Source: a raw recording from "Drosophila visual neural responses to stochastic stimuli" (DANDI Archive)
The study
The authors image neurons of the motion-detection circuit in the optic lobe of living fruit flies viewing visual stimuli. They alter ion channel expression in single cell types to ask how the timing of excitatory and inhibitory inputs relates to the speed tuning of the direction-selective T4 and T5 cells.

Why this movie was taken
It is one of many recordings of Mi1, an excitatory medulla input to T4, made in control flies and in flies with altered channel expression. This female overexpresses the potassium channel slowpoke in Mi1 (Mi1_GC6f_slo). The single panel shows two-photon fluorescence (930 nm excitation) of GCaMP6f in Mi1, brighter when calcium rises. Visual stimuli were used in the session, but what was shown during this clip is not stored. The clip is an excerpt (raw frames 8217-8996 of 10105), with 4 raw frames averaged per movie frame: 195 frames over 0-59.69 s, about 0.31 s apart, assuming the stated 13 Hz (the series header says 3 Hz, taken to be an error). Averaging hides faster changes. Frames appear already motion-corrected, which can leave black margins and jumps; bleaching is not corrected. Contrast is fixed, with 1 px smoothing. Scale is not recorded and orientation may be rotated or mirrored. Horizontal stripes or uniform flicker are probably stray stimulus light. The clip was not chosen for its content and may be uneventful.

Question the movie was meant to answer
Does Mi1 calcium fluorescence change over time in this fly during the visual session, and if so where and with what time course?

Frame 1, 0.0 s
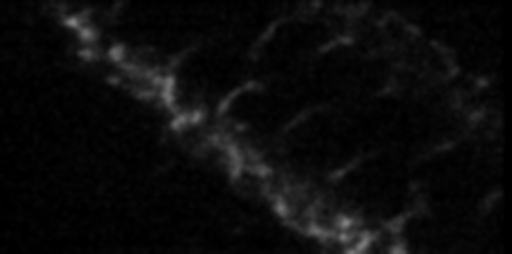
Mi1 neurons repeat across the medulla, roughly one per column, each sampling one point in visual space. From other work, L1 releases glutamate, which inhibits Mi1 through chloride channels; when light increases, L1 hyperpolarises, that inhibition lifts, and Mi1 depolarises with graded signals. L1 is not the whole story, because Mi1 keeps its ON response without its own glutamate-gated chloride channel, and GABA circuits upstream also contribute [PMC6845231]. Calcium then enters Mi1 terminals and drives acetylcholine release onto T4 dendrites in layer M10, part of the input from which T4 computes ON motion [PMC7655108]. Slowpoke is a calcium-activated potassium channel, so extra copies could hasten repolarisation and shorten or shrink Mi1 responses, although GCaMP6f and the frame averaging will blur fast kinetics.

Here the Mi1 arbors of many columns form a continuous band of varicosities, and thin neurites cross the dim neuropil between it and a fainter, curved outer zone. Mi1 arborises in layers M1, M5 and M9-M10; neurites leave only one side of the band, so it is probably the M9-M10 terminals and the outer zone M5, though the frame alone does not settle this.

GCaMP6f is modest and patchy, with some swellings brighter than their neighbours and no column group standing out strongly. Those differences may reflect resting calcium, indicator amount, arbor thickness or focus, so this frame serves as a reference rather than proof of rest or response.

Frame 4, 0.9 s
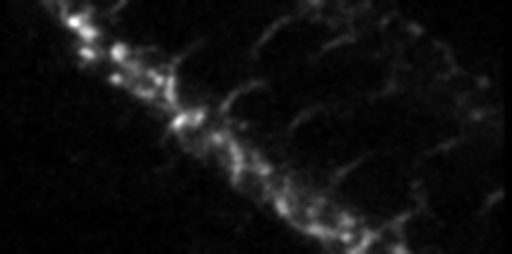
Calcium is rising in the Mi1 terminals. GCaMP6f barely changes in the first 0.3 s, then climbs over the next two frames and is still climbing at 0.9 s. The rise is largest in the compact swellings at one end of the band, about 2.5-fold, and about twofold in the cluster near its middle, but only about 40% in columns toward the other end. Because each column samples its own point in space, the gradient could mean that part of the visual field changed more, or that these columns respond more strongly.

The connecting neurites brighten only by about a fifth, unevenly, and the outer arbors hardly at all. A change in laser power should have raised them all alike, so calcium entry through voltage-gated channels in depolarised terminals is the likelier cause, probably as L1 inhibition lifts, with a little of the rise reaching some neurites. Some neurites change outline slightly, so a small focus shift may contribute. The several-hundred-millisecond climb partly reflects the indicator and averaging, and says little about slowpoke yet.

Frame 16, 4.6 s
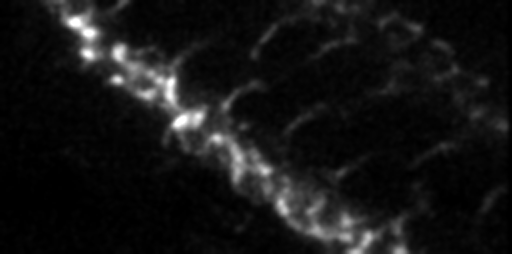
Calcium in the Mi1 terminals stays high and creeps further up instead of decaying. Between 0.9 and 4.6 s GCaMP6f gains about a quarter in the end swellings, nearly half in the middle cluster and a third toward the other end, interrupted by single-frame dips, as at 2.2 and 2.8 s. The end swellings led the first jump but do not lead this second climb.

In other work, Mi1 calcium peaks after a light step and decays to a plateau within 2 s [PMC6845231]. A continued climb therefore suggests repeated drive rather than one ON step. The unlabelled tissue beside the band, where only stray light is expected, flickers brighter and darker from frame to frame, so the fly is probably seeing a fluctuating display; each brightening would lift L1 inhibition again and GCaMP6f would sum the responses. Extra slowpoke has not prevented the calcium from staying elevated, though without a control its effect cannot be judged.

The neurites and outer arbors also brighten, by about a third or more, and some segments newly appear while others fade. Calcium may be rising there too, but a focal shift could account for part of the shared climb.

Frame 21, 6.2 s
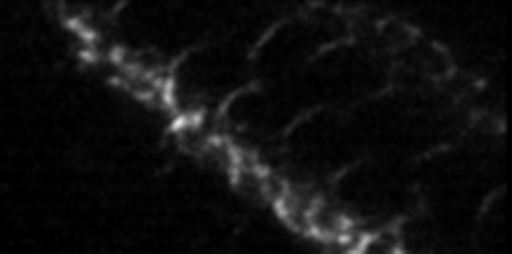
Calcium is now falling in the Mi1 terminals, abruptly after a brief dip. GCaMP6f dims at 4.9-5.2 s, returns almost fully at 5.5 s, then drops by 5.8 s and further by 6.2 s. The swellings at one end of the band lose half their signal; the middle cluster loses a third but stays among the brightest, and terminals toward the other end lose about a fifth.

The connecting neurites dim by about a quarter, less than the end swellings but no less than the far-end terminals, so they do not show that the change is confined to terminals. The unequal losses still argue against a general loss of excitation light, and calcium may be falling in neurites as well.

The dip at 4.9 s comes as stray light in unlabelled tissue is at its darkest, so it may be a real response to dimming. The larger fall comes without such darkening, so the drive probably changes in another way, perhaps by ceasing to fluctuate. L1 inhibition would then dominate again, calcium channels close, and pumps and exchangers clear the calcium. Slowpoke could aid repolarisation, but that cannot be separated here from a change in stimulus.

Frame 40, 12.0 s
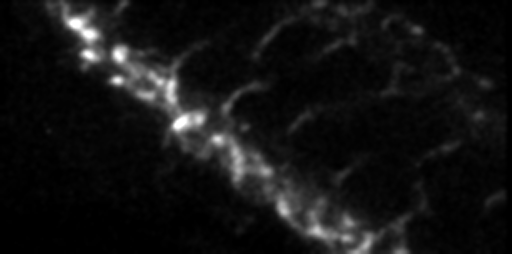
Mi1 terminals finish one calcium cycle and begin another rise. GCaMP6f in the end swellings drifts down, with a small bump near 8.5 s, to a low near 9.2 s, edges up by 10.2 s, then climbs to 12.0 s, about threefold above the low. The middle cluster rises about 2.6-fold. Terminals toward the other end stay bright until about 7.1 s before dimming, remain dim at 11.1 s and then gain about 80%. That lag could mean different light at different columns, though smaller responses also look late.

Stray light in unlabelled tissue is nearly constant from about 6 to 10 s, then swings dark and bright again as calcium rises. Its level during the quiet stretch lies between those extremes, so Mi1 is probably returning toward rest in steady light and being driven again by fluctuating light, with each brightening lifting L1 inhibition. The slow drift down would then be residual calcium and adaptation rather than a slowly fading stimulus.

Several neurites also brighten, by up to half or more, while one neurite and the outer arbors change little. That uneven pattern favours calcium over laser power. Mi1 with extra slowpoke can still produce a strong second rise.

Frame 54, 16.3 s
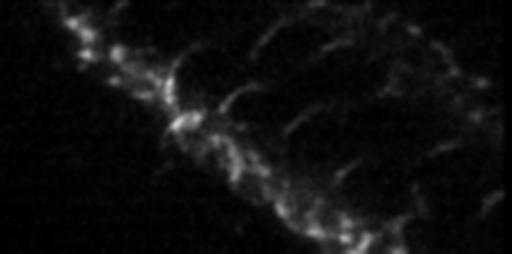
Calcium in the Mi1 terminals dips, recovers and then drops much further. GCaMP6f dims partially by 12.6 s, stays somewhat reduced at 13.5 s, climbs by 14.8 s to slightly above its 12.0 s level, and falls through 15.7 s to much lower at 16.3 s. The end swellings lose about half between 12.0 and 16.3 s, the middle cluster a third and the far-end terminals a fifth. Most connecting neurites dim modestly too, but one does not and the outer arbors hold, so a loss of excitation light is unlikely.

Terminals toward the other end now dip and recover roughly in step with the rest, only more weakly. This weakens the idea of a drifting pattern and better fits shared drive with column-to-column differences in gain.

Stray light swings irregularly until about 15 s, is brightest at 14.8 s when the terminals peak, and steadies as they fall. Mi1 therefore probably follows some of the brightening and dimming, with L1 inhibition repeatedly lifted and restored, and loses its drive when the fluctuation stops. Mi1 reaches a similar peak again within three seconds, so its calcium entry shows no obvious fatigue; slowpoke's contribution remains unresolved.

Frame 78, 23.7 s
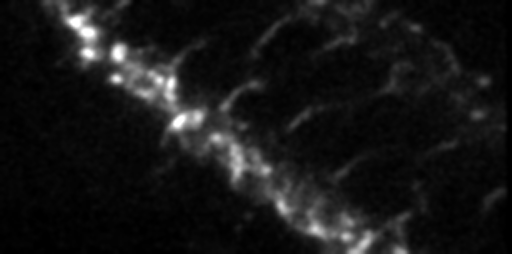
Calcium in the Mi1 terminals sinks to a longer low and then rebounds strongly. GCaMP6f falls through 17.5 s, stays low to 20.0 s, starts up at 20.6 s, reaches most of its high level by 21.8-22.5 s and has a one-frame peak at 23.7 s. Over the whole recovery the end swellings gain about 2.7-fold and the middle cluster 2.2-fold. Far-end terminals gain only about a third; they are briefly dimmer at 21.2 s while the opposite end is already high, and brighten afterwards. That offset could reflect locally different light, though it spans only two frames.

Stray light in unlabelled tissue is nearly constant through the low and fluctuates again from about 20 s, so renewed flicker in the display probably restarts the drive, lifting L1 inhibition repeatedly.

Some neurites fade and outer arbors change outline near 19 s, so focus may deepen the apparent low. Several neurites then roughly double, proportionally more than the far-end terminals, so calcium probably rises in them too, although focus may add to it. The outer arbors gain less. With extra slowpoke, Mi1 can still sustain high calcium for over a second.

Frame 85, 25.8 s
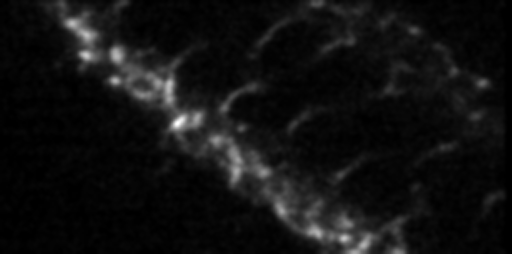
Calcium in the Mi1 terminals drops back from a brief peak, holds a level plateau, then starts to fall. GCaMP6f in the end swellings loses a fifth between 23.7 and 24.0 s, then stays nearly constant through 25.5 s, with no steady sag. The end swellings then lose about a quarter by 25.8 s. The middle cluster loses less, and terminals toward the far end change little. Connecting neurites and outer arbors remain about as visible at 25.8 s, so reduced excitation light does not easily explain the drop.

Stray light in unlabelled tissue is bright at 23.7 s, dark at 24.0 s and bright again at 24.3 s, so the peak and dip may be Mi1 following a fast change in the display. The plateau suggests that calcium entry keeps pace with extrusion while brightenings keep lifting L1 inhibition; it shows no adaptation over this second or so. The late fall probably means that drive to the end columns is weakening, although a single averaged frame cannot show whether it will last. Slowpoke's part in these steps cannot be separated from the stimulus.

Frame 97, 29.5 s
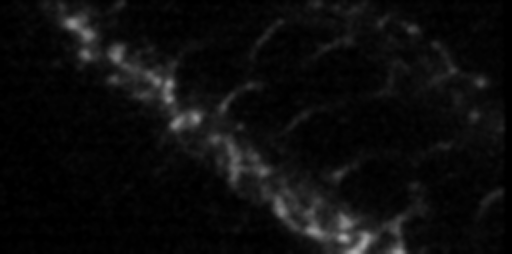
The fall in Mi1 terminal calcium that began at 25.8 s proves lasting. It is fast at first and then levels off: GCaMP6f in the end swellings halves between 25.5 and 26.5 s, which is most of the whole decline, and then stays on a low shelf until 29.2 s before slipping a little further at 29.5 s. The middle cluster loses less at first and keeps declining more slowly. Terminals toward the far end change least.

The first step is about as fast as GCaMP6f itself allows in these terminals, so drive probably stopped abruptly. Stray light in unlabelled tissue is steady throughout the decline at an intermediate level, so the display has probably stopped fluctuating rather than gone dark. L1 inhibition would then dominate and most calcium channels close; the shelf is probably residual calcium entry in steady light.

The neurite beside the middle cluster is nearly lost by 29.5 s and the neighbouring ring of varicosities fades, while other neurites and the outer arbors persist. Calcium falling in that neurite and a small focal shift could both contribute. Slowpoke's part remains unresolved.

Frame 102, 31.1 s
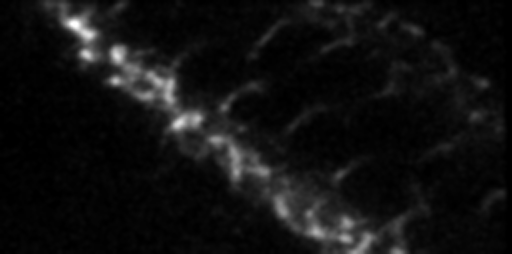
Calcium in the Mi1 terminals bottoms out and then rebounds fast. GCaMP6f dims a little more to a low at 30.2 s and edges up in parts of the band at 30.5 s. It then jumps by 30.8 s and is still climbing at 31.1 s in the end swellings, the neighbouring ring of varicosities and the middle cluster, all about twofold above the low. Far-end terminals stay dim through 30.5 s and recover only modestly.

Most of the rise takes about 0.6 s. Stray light in unlabelled tissue, steady since about 26 s, begins to vary again at 30.5-30.8 s, so a fluctuating display has probably resumed; its brightenings would lift L1 inhibition and reopen calcium channels faster than extrusion can compensate. Extra slowpoke does not prevent this quick recovery.

Neurites gain about a third and the outer arbors do not change overall, so brighter excitation cannot explain the rebound. The ring's lower side returns along with the other terminals, so its earlier loss was probably at least partly falling calcium.

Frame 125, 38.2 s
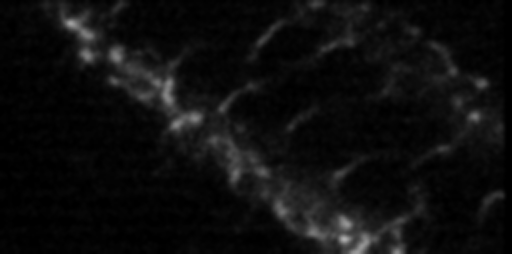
Calcium in the Mi1 terminals completes the rebound, dips, holds high again and then collapses. GCaMP6f climbs to 32.0 s, drops by about a fifth across the band at 32.6 s, returns to a broad peak at 33.5-34.8 s, sags slightly by 35.7 s and is half as bright in the end swellings by 36.9 s. The middle cluster also falls and keeps dimming to 38.2 s, when the end swellings have levelled off. Far-end terminals fall later and more modestly.

The dip begins when stray light in unlabelled tissue is at its darkest, so Mi1 may be following a brief dimming, although neurites and outer arbors dip too and movement may share in it. Stray light then steadies near 36 s, as the collapse begins, at a level close to its average during the high phase.

Most of the end swellings' fall fits within about 1.2 s, much as in the fall from 25.5 s, and near GCaMP6f's own decay. Drive therefore probably stopped abruptly when fluctuation ended, with L1 inhibition returning and calcium entry largely shutting off; slowpoke could hasten repolarisation, but this cannot be isolated here.

Most neurites dim by a quarter to a half by 38.2 s, whereas one neurite and some outer varicosities brighten during the drop. That rules out weaker excitation alone, although a focal shift makes the drop's exact size uncertain.

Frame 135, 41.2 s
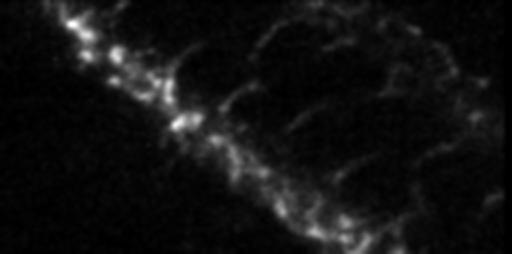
Calcium in the Mi1 terminals reaches its low, rises partway, dips, then rebounds strongly. GCaMP6f is lowest at 38.5 s, when terminals, neurites and outer arbors all dim together, so movement or focus probably deepens that one frame. It creeps up by 39.7 s, falls back at 40.3 s, then jumps by 40.6 s and climbs on to 41.2 s. The end swellings, the ring and the middle cluster roughly double over 38.8-41.2 s; far-end terminals gain about half.

The neurites brighten little on average and the outer arbors hardly at all over the same time, so stronger excitation cannot explain the rebound.

The partial rise comes while stray light in unlabelled tissue is still fairly steady, so it may be weak input, intrinsic fluctuation or movement. The 40.3 s dip is largest in the end swellings but touches the whole field for a single frame, so it cannot be used to judge how quickly these terminals clear calcium. The strong rebound starts as stray light begins to swing again, which suggests renewed flicker repeatedly lifting L1 inhibition. Whether slowpoke changes clearance needs a control.

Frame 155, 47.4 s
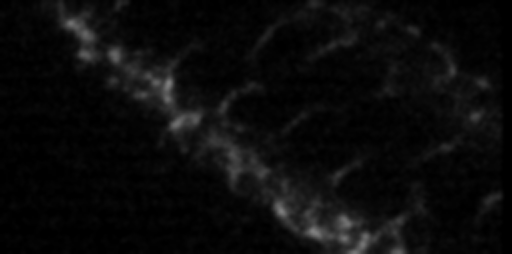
Calcium in the Mi1 terminals holds high for about four seconds, then collapses. GCaMP6f climbs to 42.2 s, dips for one frame at 43.4 s, returns to a peak at 44.0-44.3 s and stays high at 45.5 s. By 46.5 s the end swellings have lost more than half, and they are dimmer still at 47.4 s, partly because the whole field dims in that frame. Far-end terminals follow a similar sequence with smaller swings.

Stray light in unlabelled tissue fluctuates throughout the high phase and is nearly constant from about 46 s at a similar mean. Drive therefore probably stops because the display stops fluctuating, not because it goes dark; L1 inhibition dominates again, calcium entry shuts down and extrusion takes over. Several neurites also lose about 40% between 45.5 and 46.8 s, proportionally as much as the far-end terminals, so calcium may fall in them too. One neurite hardly changes, which argues against a general loss of excitation light.

At this low, the far-end terminals match or outshine the end swellings. Extra indicator in those swellings would raise their baseline too, so they more likely have larger responses, through stronger local drive or gain; higher resting calcium at the far end is also possible. Slowpoke has not prevented prolonged elevation.

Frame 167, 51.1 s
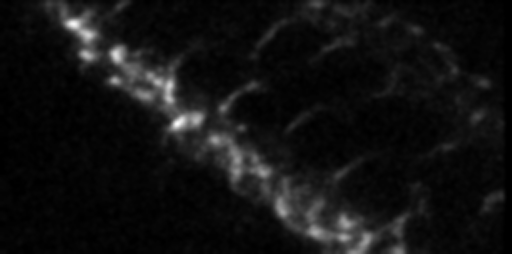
Calcium in the Mi1 terminals stays low for about three more seconds, then rebounds sharply. GCaMP6f rises slightly at 47.7-48.0 s, wavers, and by 49.8 s is back near its 47.4 s level. It edges up by 50.5 s and jumps at 50.8-51.1 s in the end swellings, the ring beside them and the middle cluster together. Far-end terminals brighten less.

The repeated return to a similar low suggests a floor where residual calcium entry balances extrusion, probably with L1 inhibition keeping most calcium channels closed. Stray light in unlabelled tissue is nearly constant until about 50 s, so this looks like the Mi1 floor in steady light; the small wavers are probably movement or intrinsic. Stray light changes again at 50.5-51.1 s, as the steep rise begins across many columns, which fits fluctuating light lifting the inhibition. Several neurites brighten by up to about two thirds but others do not, so uniformly stronger excitation light is unlikely.

The end swellings go from about matching the far end to clearly outshining it, supporting larger responses there rather than simply more indicator. Even after so many cycles, Mi1 with extra slowpoke still responds strongly.

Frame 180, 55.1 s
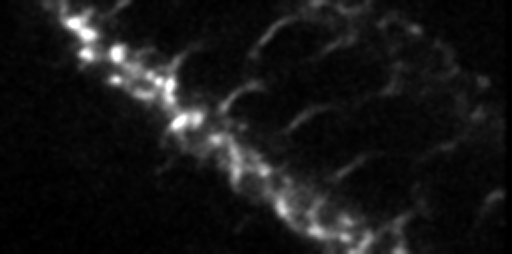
Calcium in the Mi1 terminals completes the rebound and holds high. GCaMP6f climbs to 52.3 s, dips through 52.6-53.5 s, recovers by 53.8 s and stays raised in the end swellings, ring and middle cluster through 55.1 s. Far-end terminals reach equal peaks near 52.3 and 53.8 s and are hardly dimmer at 55.1 s, so they show no clear adaptation. The dip begins as stray light in unlabelled tissue swings from bright to dark, and the peaks at 52.3 and 53.8 s fall on bright moments, so part of it may be a response to light, although softer outlines suggest movement too. Most neurites brighten along with the terminals, while outer varicosities change little.

This is the sixth strong rise, after those near 1, 11, 21, 31 and 41 s, with marked falls roughly midway between them: a cycle of about 10 s. In every cycle the stray light fluctuates during the high phase and is nearly steady during the low one, at much the same mean. Probably about five seconds of fluctuating light alternate with five of steady light; each brightening lifts L1 inhibition and Mi1 adds up the ON responses, although the missing stimulus record leaves this unproven. Mi1 with extra slowpoke sustains calcium for seconds in each cycle.

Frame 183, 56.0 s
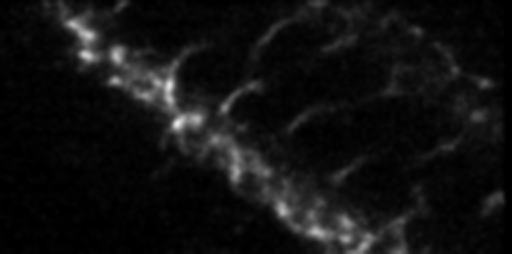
Calcium in the Mi1 terminals holds for another half second, then drops abruptly. GCaMP6f sags a little through 55.7 s, but in the next frame, 56.0 s, the end swellings, the ring beside them and the middle cluster lose about 30%. Far-end terminals dim in the same frame by about 15%, which favours a shared loss of drive with different response sizes over a pattern sweeping across columns, at least for this fall.

The fall begins about five seconds after the 51 s rise and roughly ten after the previous collapse, as the proposed cycle predicts. If that cycle is right, the display has probably stopped fluctuating, so brightenings no longer lift L1 inhibition, and calcium entry shuts down while extrusion continues; the stray light does not show a marked darkening that would point to a black screen. Connecting neurites and outer arbors dim too, by up to a quarter, much as the far-end terminals do. A small loss from focus or movement may therefore be shared by the whole field, but it is too small to explain the end swellings. One averaged frame catches only the onset, so slowpoke's effect on the decay cannot be judged.

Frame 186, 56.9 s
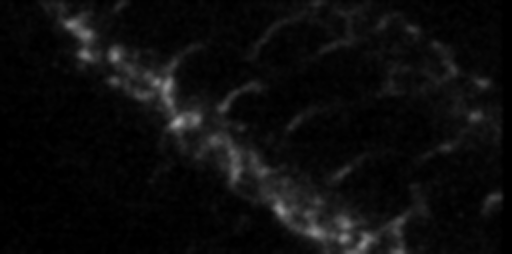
Calcium in the Mi1 terminals keeps falling, so the drop that began at 56.0 s is a real collapse rather than a brief dip. GCaMP6f in the end swellings dims by 56.3 s, changes little at 56.6 s and falls again by 56.9 s. The middle cluster and the upright process beside the ring hold on longer and dim strongly in the last step, while far-end terminals dim modestly, also mainly then.

A decline spread over about 1.2 s resembles the other collapses and fits GCaMP6f's decay after drive largely stops: L1 inhibition probably returns, calcium entry shuts down and extrusion continues. Stray light stays near its middle level, so the end of fluctuation remains a better explanation than a dark screen. The middle cluster's delay could reflect slower clearance there.

Several connecting neurites lose nearly half, as much as the terminals, so calcium is probably falling in them too, with focus adding some of the last step. The outer varicosities lose much less, which argues against a uniform loss of excitation light. Slowpoke's contribution remains unresolved.

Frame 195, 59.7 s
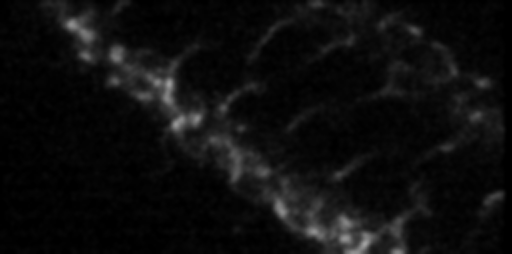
Calcium in the Mi1 terminals stays in its low phase, with no rebound like that of 51 s before the clip ends. GCaMP6f in the end swellings, ring and middle cluster recovers partially by 57.8 s, sags by 58.8 s, dips at 59.1 s and partly returns by 59.7 s. Neurites and outer varicosities dim with the terminals at 59.1 s, by about as much, so that dip is probably mostly movement or focus rather than calcium. Several neurites are also clearer by 57.8 s, so the 56.9 s note probably overstated the final step of the collapse.

Stray light in unlabelled tissue is again nearly steady, so the wavering probably owes little to the stimulus, while L1 inhibition mostly keeps calcium entry low. The next rise, expected near 61 s, falls outside the clip.

Overall, Mi1 calcium in this fly alternates between high and low states about every 10 s, most strongly in the end swellings, ring and middle cluster, and the peaks do not shrink over six cycles. Alternating fluctuating and steady light is the likely driver; slowpoke's effect needs matched control flies and the stimulus record.

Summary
Mi1 neurons carry brightness signals, column by column, to T4. In other work, light increases lift L1's glutamatergic inhibition, with GABA circuits also contributing [PMC6845231], so Mi1 depolarises, calcium enters its terminals and acetylcholine is released. Here, GCaMP6f in a band of Mi1 varicosities, probably the M9–M10 terminals, alternates between high and low states. Calcium rises steeply near 1, 11, 21, 31, 41 and 51 s, stays raised for several seconds with smaller dips, and falls near 6, 16, 26, 36, 46 and 56 s. In the end swellings most of each fall takes about 1–1.5 s, followed by a low, slowly drifting floor. The end swellings, the adjoining ring and the middle cluster roughly double in each high phase; far-end terminals gain about a quarter. Peaks do not shrink over the six cycles. Stray light in unlabelled tissue fluctuates in every high phase and is nearly steady in every low one, at a similar mean, so the drive is probably alternating epochs of fluctuating and steady light rather than bright and dark. Despite extra slowpoke, Mi1 sustains high calcium for seconds. Mi1 in a control fly from the same dataset also shows high states lasting seconds, but without matched stimuli slowpoke's effect cannot be told.

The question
Yes for whether, where and when. Mi1 fluorescence changes with a period of about 10 s, if the 13 Hz rate is right: about five seconds high, five low. Changes are largest in the end swellings, ring and middle cluster, and smaller in far-end terminals. Several connecting neurites share the cycle, by about 40–75%, while one neurite and the outer arbors do not follow it consistently, so varying excitation light is an unlikely cause. Single-frame dips across the whole field, as at 38.5, 47.4 and 59.1 s, are probably movement or focus. The cause is only inferred: stray-light flicker links the high phases to a fluctuating display, but the stimulus record is missing. The movie cannot reveal faster kinetics or isolate slowpoke's effect.

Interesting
1. Mi1 calcium is high when the light fluctuates and low when it is steady at a similar mean. Within high phases, fast dips and peaks also tend to coincide with darker and brighter stray light. Mi1 may rectify, responding to each brightening more than to each dimming, so GCaMP6f sums to a raised level. Confidence is moderate, because stray light is only a proxy for the display. Repeating the clip with the stimulus recorded and its contrast varied at constant mean would test this.

2. Columns differ in response size. Far-end terminals outshine the end swellings in several low phases but are much dimmer in high ones, so indicator amount alone is a poor explanation. Local light drive, gain or resting calcium could differ. I am fairly sure of the difference, but not its cause. Full-field flashes with receptive-field mapping and a calcium-insensitive red marker would test it.

3. The cycle reaches several neurites but not clearly the outer arbors, probably M5. Neurites gain proportionally more than far-end terminals, so calcium entry may not be confined to the terminals. The outer arbors may belong to less driven columns, respond more weakly, or be masked by focus shifts. Confidence is low to moderate. Volumetric imaging with a structural marker, plus voltage imaging, could separate these.

